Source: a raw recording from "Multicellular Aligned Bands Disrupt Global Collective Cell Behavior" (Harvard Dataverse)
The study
The authors confine primary pig aortic valve interstitial cells to microcontact-printed circular collagen islands, nominally 400 µm across, on polyacrylamide gels of about 20 kPa, and study how the cells behave collectively. Separate experiments image untreated islands daily, or islands after calcium depletion.

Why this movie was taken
It is one of several time-lapses of single untreated islands, made to follow cells continuously over about a day; it was not chosen for what it shows and may be uneventful. Cell type is inferred from the paper. Grey is phase contrast. Red is the authors' overlay, inferred to be propidium iodide (nuclei of dead cells), reportedly applied at the start; its brightness is uncalibrated and changes across the experiment, so fading does not mean recovery or clearance. There are 50 frames, with no printed clock or scale; 30 min per frame (about 24.5 h) and about 1 µm per pixel are inferred. Culture age at the start is unknown; no stimulus is recorded. The crop follows the island; any black margins lie outside the camera field. Grey is divided by each frame's median; abrupt whole-frame focus or shading changes are artefacts.

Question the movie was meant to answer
How do cell arrangement, shape, movement and death on a confined island vary over time and with position, if at all?

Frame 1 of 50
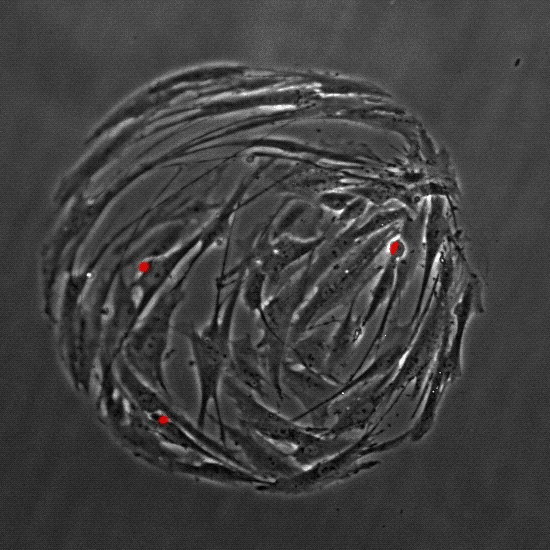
Aortic valve interstitial cells, the fibroblast-like cells that maintain valve matrix, are sharing a round collagen island on a compliant gel. In such cells, integrins typically grip the collagen while actomyosin stress fibres pull on the gel and, through cell-cell contacts, on neighbours. Because the surrounding gel carries no printed collagen, the island's edge confines the cells, so tension and alignment can build up across the group. The movie asks whether arrangement, movement and death then vary with time or with position.

The population is already well spread and ordered by region. Edge cells are long, thin and bundled along the rim, as expected where a boundary guides elongated cells. Interior cells point in more varied directions, some with branched processes, and smooth areas between them may be bare collagen or very thin lamellae. The ring is not symmetric: many cell bodies and processes converge on a compact knot near one stretch of rim, possibly a focus of contraction, though one frame cannot show force.

Propidium iodide, which enters cells with broken membranes, marks three probable dead nuclei, one in a rounded cell just inside the knot and two on the opposite side. Three are too few to suggest a spatial pattern, and most cells remain spread and attached.

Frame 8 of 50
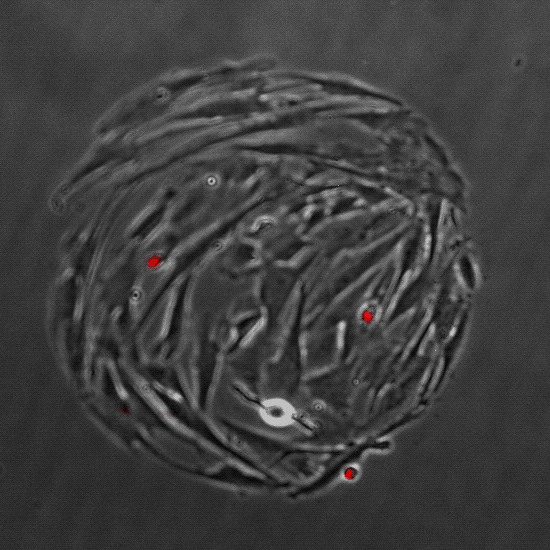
Interior cells are probably dividing while the rim bundles persist. Cells round up and brighten one after another, exclude propidium iodide, and soon lose that shape. The first, near the centre, is round in frame 4. One near the knot is round in frame 5, gives way to two rounded neighbours in frame 6, and has largely flattened by frame 8. Another, on the opposite side, is round in frame 6 and a two-lobed, elongated body in frame 7. A third interior cell is now round, held by thin processes on both sides. Mitotic rounding, then cytokinesis and respreading along the old axis, fits best; chromosomes are not visible, so brief contraction remains possible.

Cells still bend around the knot, although softer focus hides its detail. Spindle-shaped cells confined to a disc typically leave two such alignment defects [PMC8767198], so geometry may maintain it as well as contraction. The dead cell beside it drifts about 75 µm, mostly around the island and only about 25 µm inward, probably carried by moving neighbours. Of the two opposite, one barely moves; the other's propidium iodide smears from frame 3 and parts into two faint traces about 40 µm apart, probably as neighbours drag its remains. A further dead cell, first seen off the island in frame 3, probably floated to the rim, so it is not evidence of edge death.

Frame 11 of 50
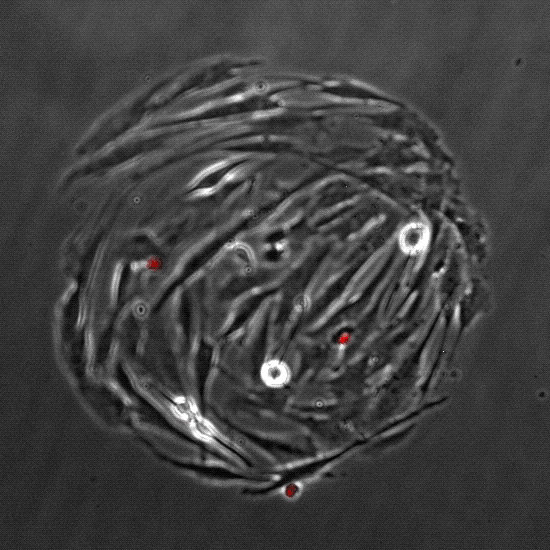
Division probably continues and now reaches the rim bundles, so it is not only an interior activity. The cell that was round in frame 8 becomes a bright, lobed body in frame 9 and flattens by frame 10. A central cell rounds in frame 10 and gives way to two flattening bodies in frame 11, while a cell in a rim bundle changes from a spindle to a two-lobed body pinched across the bundle's axis, as in cytokinesis. Its likely daughters lie in line with their neighbours, which may help preserve the bundle. Two more cells are now round, one just inside the knot. None takes up propidium iodide, which argues against death as the cause of rounding.

The inner dead cell drifts another 30 µm or so, about 10 µm of it inward, while the intact opposite one stays put, so movement remains local. The dead cell outside the rim slides about 60 µm along it in 1.5 hours, roughly keeping pace with the advancing end of a long rim cell, or overlapping pair. It is probably stuck to living cells and towed.

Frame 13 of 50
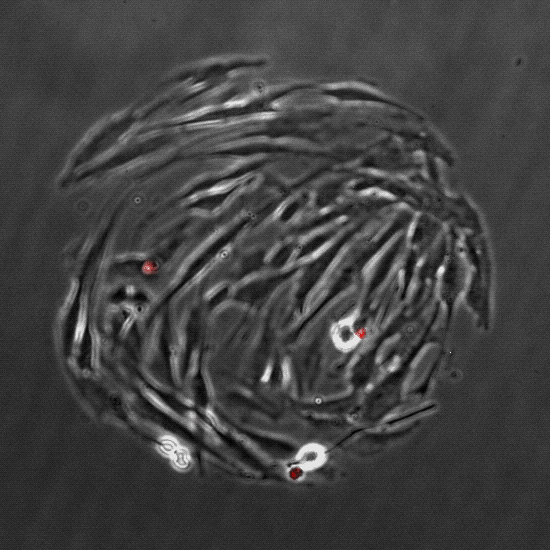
Several cells probably pass through division together, now including cells at the outermost rim, so neither the edge nor the interior is quiescent. The cell that was round just inside the knot becomes lobed, then flattens. Near the upper rim bundles, a bright spindle pinches into two lobes and respreads as slender bodies along much the same axis. At the edge, a spindle becomes a two-lobed pair lined up along the rim. These steps take about 30 minutes each, and none of these cells takes up propidium iodide, which favours cytokinesis over death. The round central cell leaves only paired bright margins, which could be two daughters or two sides of one flattening cell.

Part of the long rim cell or pair rounds up, keeping thin processes along its old axis, while the attached dead cell shifts about 15 µm inward, supporting mechanical coupling. The inner dead cell reverses, moving about 18 µm back along its earlier path as a living neighbour rounds against it, so its transport is not steady.

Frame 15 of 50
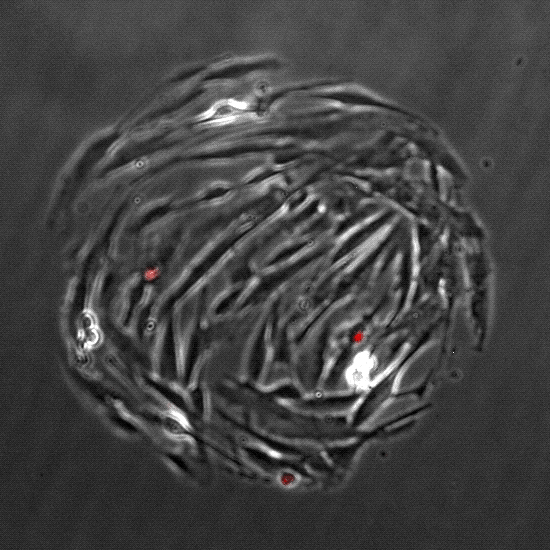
The cells keep dividing, probably, while living rim cells stretch further around the island. At the left rim, a spindle rounds and becomes a two-lobed pair lying along the edge; another cell just inside the upper bundles pinches into two lobes and flattens along its old axis within an hour. The outer pair seen in frame 13 respreads into slender bodies along the rim, strengthening the division reading. A bright, lobed cluster near the inner dead cell may be another dividing cell, though blebbing is possible; it excludes propidium iodide.

The upper-left bundle extends about 40 µm along the rim and the right-hand bundle about 25 µm, in opposite senses around the island. This fits edge-guided elongation or migration better than whole-island rotation.

The rounded lower-rim cell respreads as its attached dead cell shifts slightly back outward, consistent with towing. The inner dead cell barely moves as its rounded neighbour flattens, so that rounding need not have pushed it. No new dead nucleus appears.

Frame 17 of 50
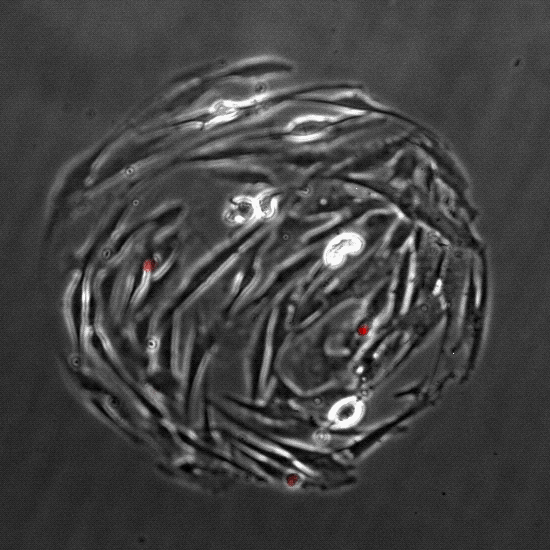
The interior cells go on dividing, probably, with several at different stages at once. Near the centre, one elongated cell draws into an oval and then indents on one side, as an ingressing cleavage furrow would. Another rounds on thin processes and becomes two lobes with small blebs, which often accompany cytokinesis. In the upper bundles, a spindle rounds, then stretches into a lobed pair along its old axis, while a neighbour begins to swell.

The bright cluster beside the inner dead cell flattens within 30 minutes, favouring division over death, though its daughters cannot be traced individually. By frame 17, a long cell beside it has apparently rounded, with small beads nearby that may be retraction remnants. The left-rim pair respreads along the edge.

The right-hand bundle advances another 35 µm along the rim, whereas the upper-left bundle slows to about 20 µm, so edge migration is uneven. The three remaining dead nuclei shift only slightly, and none is added.

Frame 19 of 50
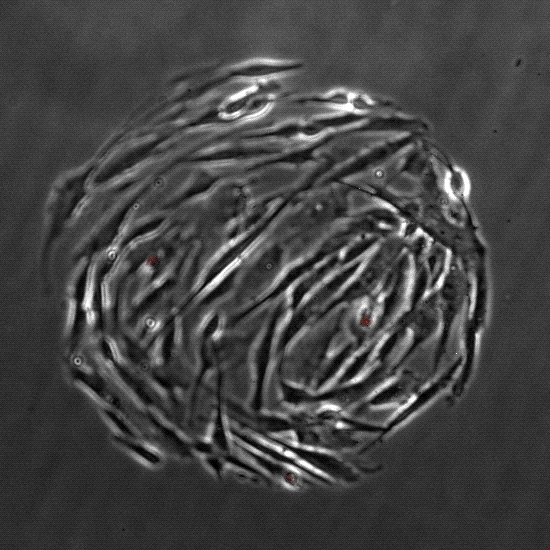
Division probably shifts toward the rim over this hour as the interior cells finish. The two central cells, one furrowed and one lobed and blebbing, have flattened by frame 18. The rounded cell near the lower rim becomes a lobed body with elongated arms, then spreads by frame 19, favouring division over injury. In the upper bundle, the swollen spindle also becomes lobed and respreads along the bundle.

At the outer edge, a cell rounds at the top rim in frame 18 and forms a two-lobed pair along the edge by frame 19. Another on the left rim rounds, then returns to slender shapes without a visible furrow, so transient contraction remains possible. A right-rim cell is now rounding.

Respread interior cells lie largely parallel, still converging on the stretch of edge where the initial knot lay, probably guided by neighbours. The right-hand bundle advances about 20 µm more. No dead nucleus is added; dimmer propidium iodide does not mean recovery.

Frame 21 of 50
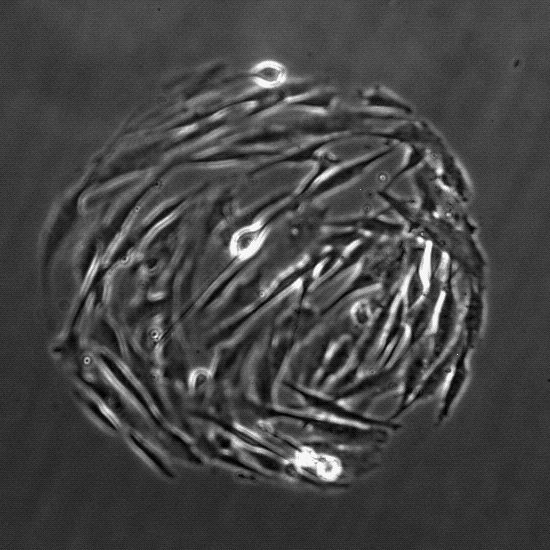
The cells probably keep dividing at the rim and begin rounding again inside, so the shift toward the rim I described at frame 19 was only a lull. The right-rim cell becomes a blebbed cluster in frame 20, then gives way to flatter bodies and small beads. At the lower rim, a cell rounds beside the attached dead cell and becomes a lobed pair along the edge. The earlier top-rim pair respreads into slender bodies, supporting cytokinesis there.

Near the centre, a long spindle now rounds while keeping thin processes along its old axis, which could guide daughter respreading. The cell leading the upper bundle also rounds, interrupting that bundle's advance; division or brief retraction could explain either. The right-hand bundle moves about another 25 µm along the rim.

Propidium iodide signal is no longer visible, although the inner dead cell's probable remnant persists. Its absence therefore no longer helps exclude death in newly rounded cells.

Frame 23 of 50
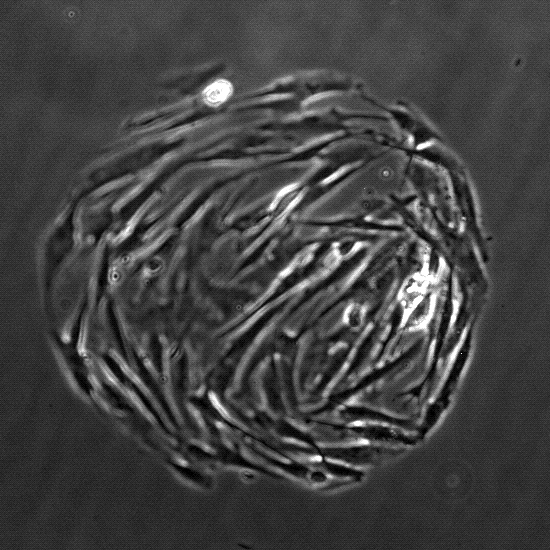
The central cell completes what is very probably a division: the rounded spindle of frame 21 becomes a two-lobed body along its old axis, then separates into slender bodies in line with their neighbours. This strengthens the idea that retained processes guide respreading, as in other cultured cells [PMC7614879]. The lower-rim pair also flattens along the edge, and the adjacent dead remnant shifts about 28 µm with it, consistent with towing.

Near the right edge, a bright spindle rounds, then becomes a heavily blebbed, irregular cluster. Division with blebbing is plausible, but death cannot be excluded without a useful propidium iodide signal.

Rim cells approach the island's lower edge from both sides. The right-hand bundle advances about 20 µm and meets the lower cells, closing the rim gap, while a left-hand cell moves about 40 µm. The rounded upper-bundle cell, if the same one, shifts about 50 µm back along the rim without a visible furrow, perhaps because rounding weakened its adhesion and its tether recoiled.

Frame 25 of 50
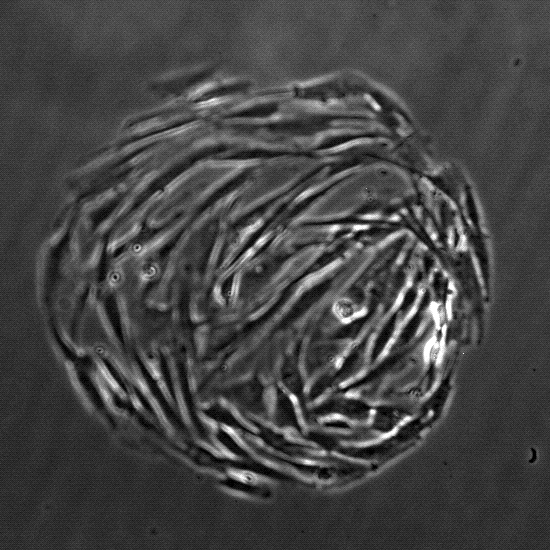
The irregular cluster near the right edge was probably dividing rather than dying. Its blebs give way to long, bright bodies in frame 24 and slender, attached cells lie there by frame 25, a course that degenerating cells would rarely follow. Just outside it, a rim spindle is apparently replaced by two bright lobes joined by a thin waist along the edge, possibly a new cytokinesis, although daughters of the cluster could have moved there. The rounded upper-bundle cell flattens along the rim within an hour; without a clear furrow, division and temporary detachment both remain possible.

Rim cells keep sliding in opposite senses toward the lower edge. The left-hand stream's leading tip advances steadily, about 50 µm, while right-rim cell ends descend by roughly 40 to 60 µm. This again argues against whole-island rotation. The island spans about 440 µm on the inferred scale, close to the nominal 400, so the distances quoted may be about a tenth too large.

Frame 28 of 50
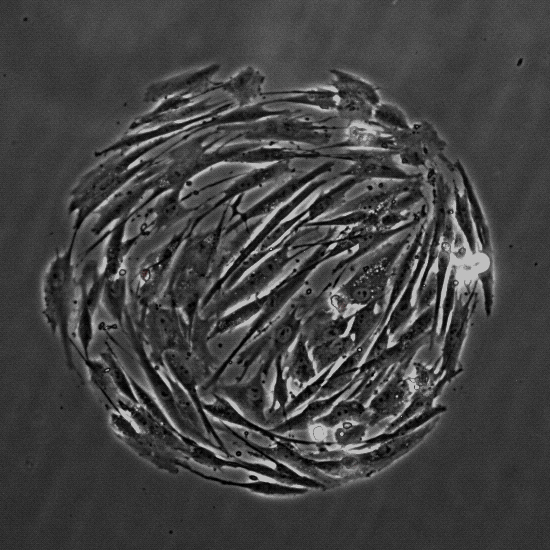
The cells probably keep dividing at the rim and inside it. The pair joined by a thin waist near the right edge becomes two bodies lying end to end along the edge by frame 26, favouring cytokinesis. Where the lower one lay, a dark, irregular, granular body with beads appears in frame 27 and persists; it shows no obvious propidium iodide and could be that daughter degenerating, or debris. A lower interior cell rounds and lobes in frame 27 on thin retraction fibres; by frame 28 a round body remains beside flatter cells, so its daughters cannot be assigned. On the right rim, a descending cell has apparently rounded into a lobed body, interrupting that stream, while the left-hand tip advances about 45 µm along the lower edge.

Interior cells on the side away from the knot now lie mostly parallel to the nearby edge, where the slanted alignment of frame 19 had prevailed, so rim-like order probably extends further inward. Sharper focus shows broad, thin cells with clear nucleoli among the interior spindles, so some smooth areas I thought might be bare are occupied.

Both older inner dead remnants again show faint propidium iodide, so its apparent loss was at least partly optical.

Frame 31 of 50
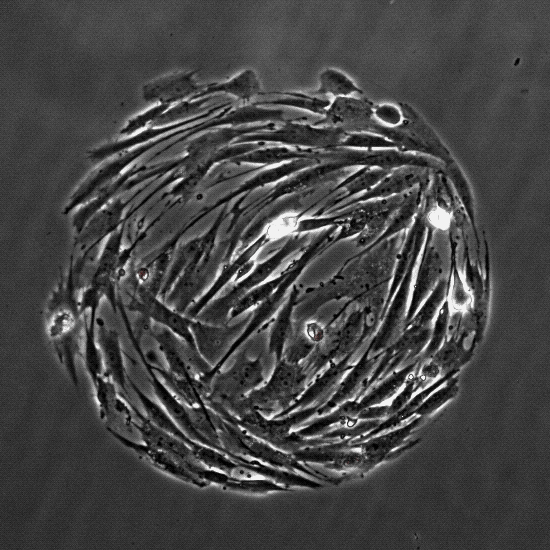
The cells probably keep dividing, but the right-rim cell that rounded earlier is slow to resolve. It stays compact in frame 29, becomes a long body with a blebbed cluster in frame 30, and by frame 31 leaves a teardrop-shaped cell respreading on a thin process. A bright body about 80 µm higher could be its displaced sister or a newly rounding neighbour. The round cells in the upper bundle and lower interior flatten within 30 minutes, while an upper interior spindle newly rounds along its axis.

A blebbed cluster appears in frame 29 just outside the left rim, where the adjoining rim cell stays spread, and shifts onto the edge by frame 31. It more likely settled from the medium, as a dead cell or debris, than rounded up there; it shows no obvious propidium iodide, which is weakly informative here. The granular body inside the lower-right rim also persists, so it is not a cell in ordinary division.

The inner dead remnant moves about 40 µm around the centre rather than inward, probably carried by the broad, thin cell beside it. The opposite remnant barely moves, so transport remains local.

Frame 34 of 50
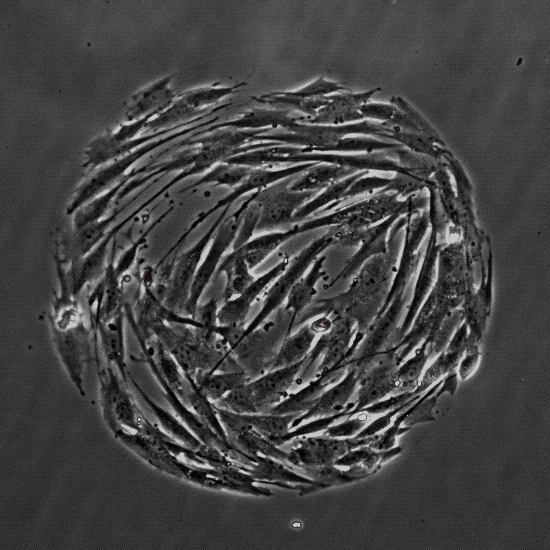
The interior cells reach a probable lull in division, while one right-rim body stays rounded for unusually long. The upper interior spindle gives way to flat, bright-edged bodies by frame 32 and has respread by frame 33, so it probably divided, although no furrow is visible. By frame 34 no interior cell is clearly round; an earlier lull soon ended, so this need not mean lasting arrest.

The teardrop-shaped right-rim cell regains two thin processes, then flattens by frame 33. Its bright neighbour stays compact and becomes lobed through frame 34, at least 1.5 hours, which makes ordinary division less likely; stalled division or degeneration is possible, and absent propidium iodide is weak evidence against death. The left-rim cluster, which probably settled there, remains attached after 2.5 hours.

Broad top-rim cells that bulged outward become spindles along the edge, while the lower-right rim grows ragged, perhaps from local retraction. The inner dead remnants barely move.

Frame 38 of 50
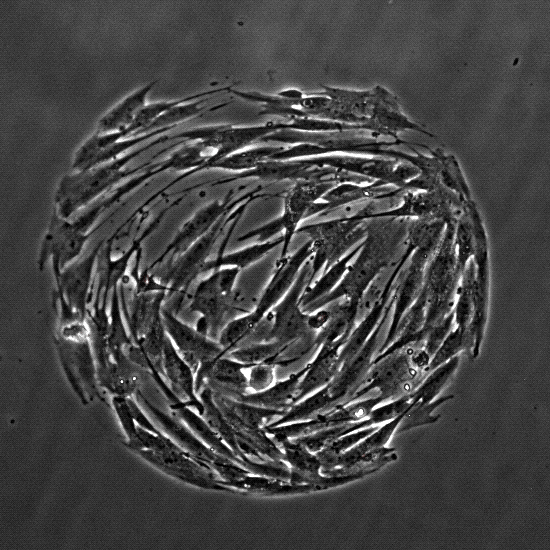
The interior cells resume rounding, so the lull was brief. Frames 35 to 37 show few clear rounding events, then by frame 38 a lower interior cell has drawn up into a ball held by bright-edged attachments and an upper-bundle cell has become a bright oval. Both probably are entering mitosis, though neither shows a furrow yet.

One granular interior cell meanwhile migrates roughly 75 µm toward the upper bundles between frames 35 and 38, ending with a tapering tail behind it. It crosses its neighbours' alignment, so contact guidance does not dictate every path. Right-rim cells still extend down along the edge.

The compact right-rim body is gone by frame 35, with a broad, granular cell in its place; late respreading fits best, which weakens the suspicion of degeneration, although detachment remains possible. The left-rim cluster has now lasted 4.5 hours, making ordinary division unlikely. The dark, granular body with beads inside the lower-right rim, present since frame 27, is still there, which fits a degenerating cell or debris. The inner dead remnants barely move.

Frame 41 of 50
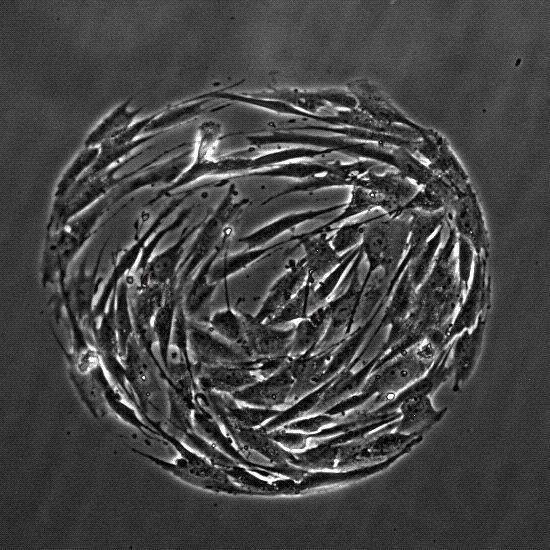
Both cells that had drawn up in frame 38 probably divide. The lower interior cell is two bright lobes in frame 39 and gives way to flat, dark bodies by frame 40. The upper-bundle cell, probably the former oval, is round in frame 39, two-lobed in frame 40 and respreading by frame 41. Its lobes lie across the bundle, and a ruffled end spreads about 30 µm outward, so retained processes and neighbours do not always set the daughters' path, as earlier divisions suggested. Realignment with the bundle may follow.

The left-rim cluster, now six hours old, slides about 33 µm along the edge, probably carried by the left-hand stream, which fits an attached degenerating body or debris better than a dividing cell. Right-rim cells also advance about 40 µm toward the lower edge.

The granular migrating cell has apparently turned and travelled about 60 µm alongside the upper bundles, so contact guidance may resume after it crosses its neighbours. Many cells 50 to 100 µm from the centre now lie closer to the ring direction than they did three to four hours earlier, so circular order probably spreads further inward. The inner dead remnants stay put.

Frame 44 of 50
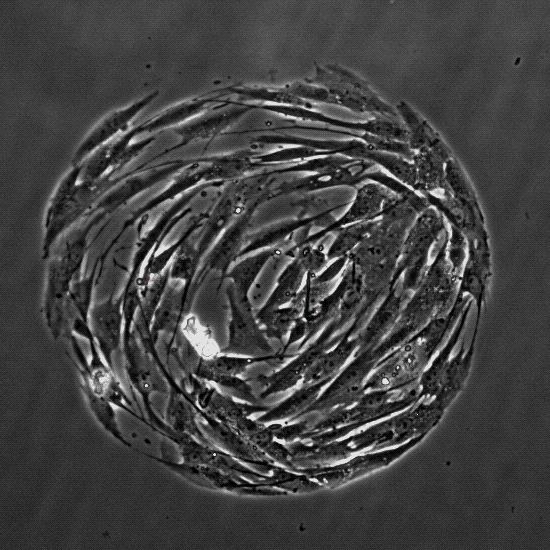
The cells go through another probable burst of division, inside and at the rim. A lower interior cell is two-lobed along its neighbours' axis in frame 42 and flattens by frame 43. On the right rim, a body rounded in frame 42 becomes two lobes stacked along the edge, then respreads by frame 44. A third cell, left of centre, rounds sharply in frame 43 and becomes a long, blebbed, two-lobed body by frame 44; a smooth gap widens beside it, probably because it and a neighbour withdrew their spread margins.

The ruffled upper-bundle daughter loses its outward end within an hour, leaving slender cells along the bundle, so the realignment I suggested probably occurred.

Rim cells still move in opposite senses: an upper-left tip advances about 30 µm as a broad top-rim cell slides toward it. Cells also fill the ragged lower-right notch. The left-rim cluster, now 7.5 hours old, drifts another 23 µm along the edge, still favouring passive transport.

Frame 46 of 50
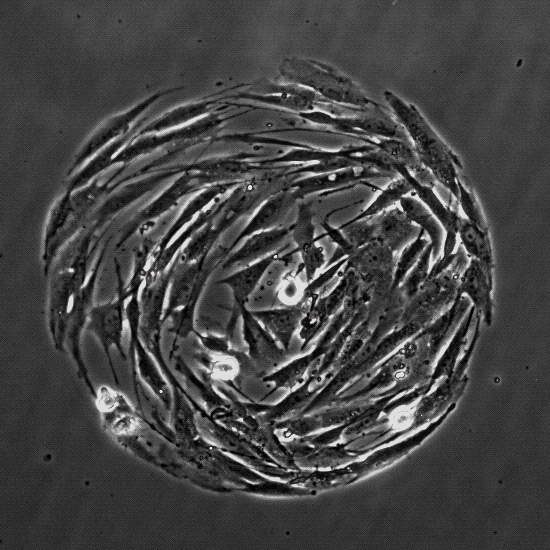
The interior cells keep dividing, and the left-of-centre cell now gives some of the clearest evidence of it. Its two lobes separate by frame 45 into compact bodies joined by a thin strand, as expected of an intercellular bridge late in cytokinesis. By frame 46 one daughter has probably flattened into a dark spindle, but the bright ball below it could be the other daughter or a flat neighbour newly rounding. A central cell and another inside the lower-right bundles also round within the last 30 minutes, probably entering mitosis. A wider gap around the central cell suggests it withdrew its spread margins.

At the left rim, a second rounded body appears in frame 45 behind the long-lived cluster, and both slide about 25 µm along the edge by frame 46. It may be a rounding neighbour or part of the cluster; either fits transport by the left-hand stream. The broad top-rim cell and upper-left tip still converge, while a right-rim tip advances about 25 µm downward.

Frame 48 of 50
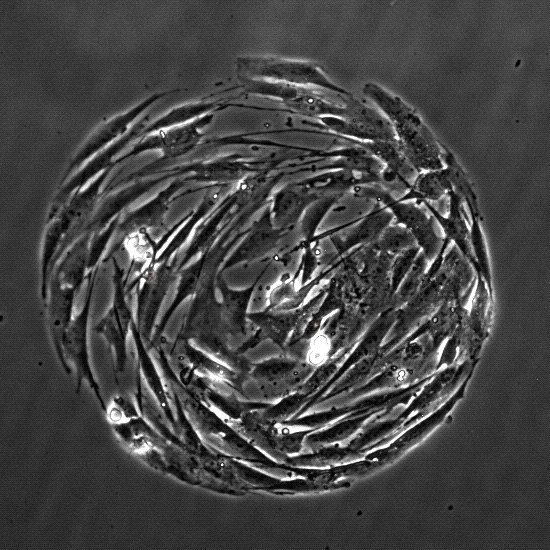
The interior cells keep dividing, probably, and reclaim space that earlier rounding had opened. The central cell becomes a lobed body in frame 47 and flattens into broad, bright-edged margins by frame 48. Below it, a newly round cell becomes two tight lobes within 30 minutes, strongly suggesting cytokinesis. The ball left of centre flattens beside the dark spindle without visibly forming lobes, favouring the second daughter over a neighbour entering mitosis, as I had left open. The adjacent gap largely fills as a broad, thin cell spreads across it.

The lower-right bundle cell flattens by frame 47, too quickly to show a furrow. In the left interior, a round cell appears in frame 47 and a blebbed cluster lies about 60 µm away by frame 48; whether they are the same cell is uncertain.

The top-rim cell advances about 40 µm while the upper-left tip hardly moves, so their convergence is now one-sided. The long-lived left-rim cluster drifts another 25 µm.

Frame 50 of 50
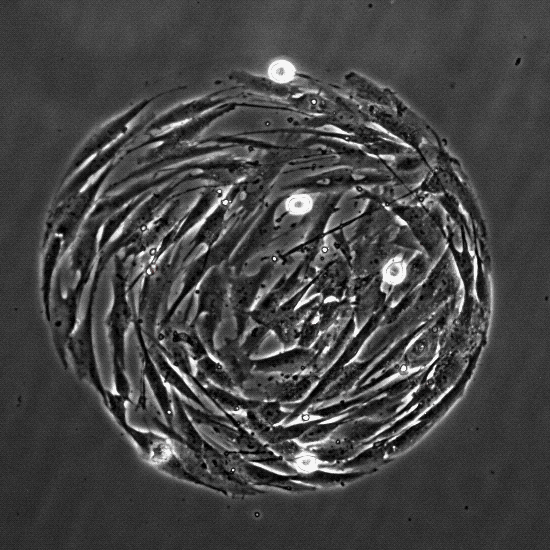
The cells end the movie still in a probable burst of division, at the rim and inside it. The two tight lobes below the centre become separate bright, elongated bodies by frame 49 and slender attached cells by frame 50, completing a likely cytokinesis. The left-interior blebbed cluster also flattens within 30 minutes, favouring division over death.

Four other cells are rounded by frame 50: one at each of the top and lower rims, one in the upper interior and one right of centre. The upper interior cell first draws into a bright-edged spindle, and the top-rim cell narrows and advances about 25 µm before rounding, so probable mitotic entry interrupts its migration. Their outcomes are unrecorded, and the weak propidium iodide cannot exclude death.

The second left-rim body vanishes by frame 49, favouring a briefly rounded neighbour. The original cluster, now 10.5 hours old, drifts another 18 µm. Overall, the boundary appears to guide rim cells without confining division to the edge, while movement stays local and confirmed death remains sparse.

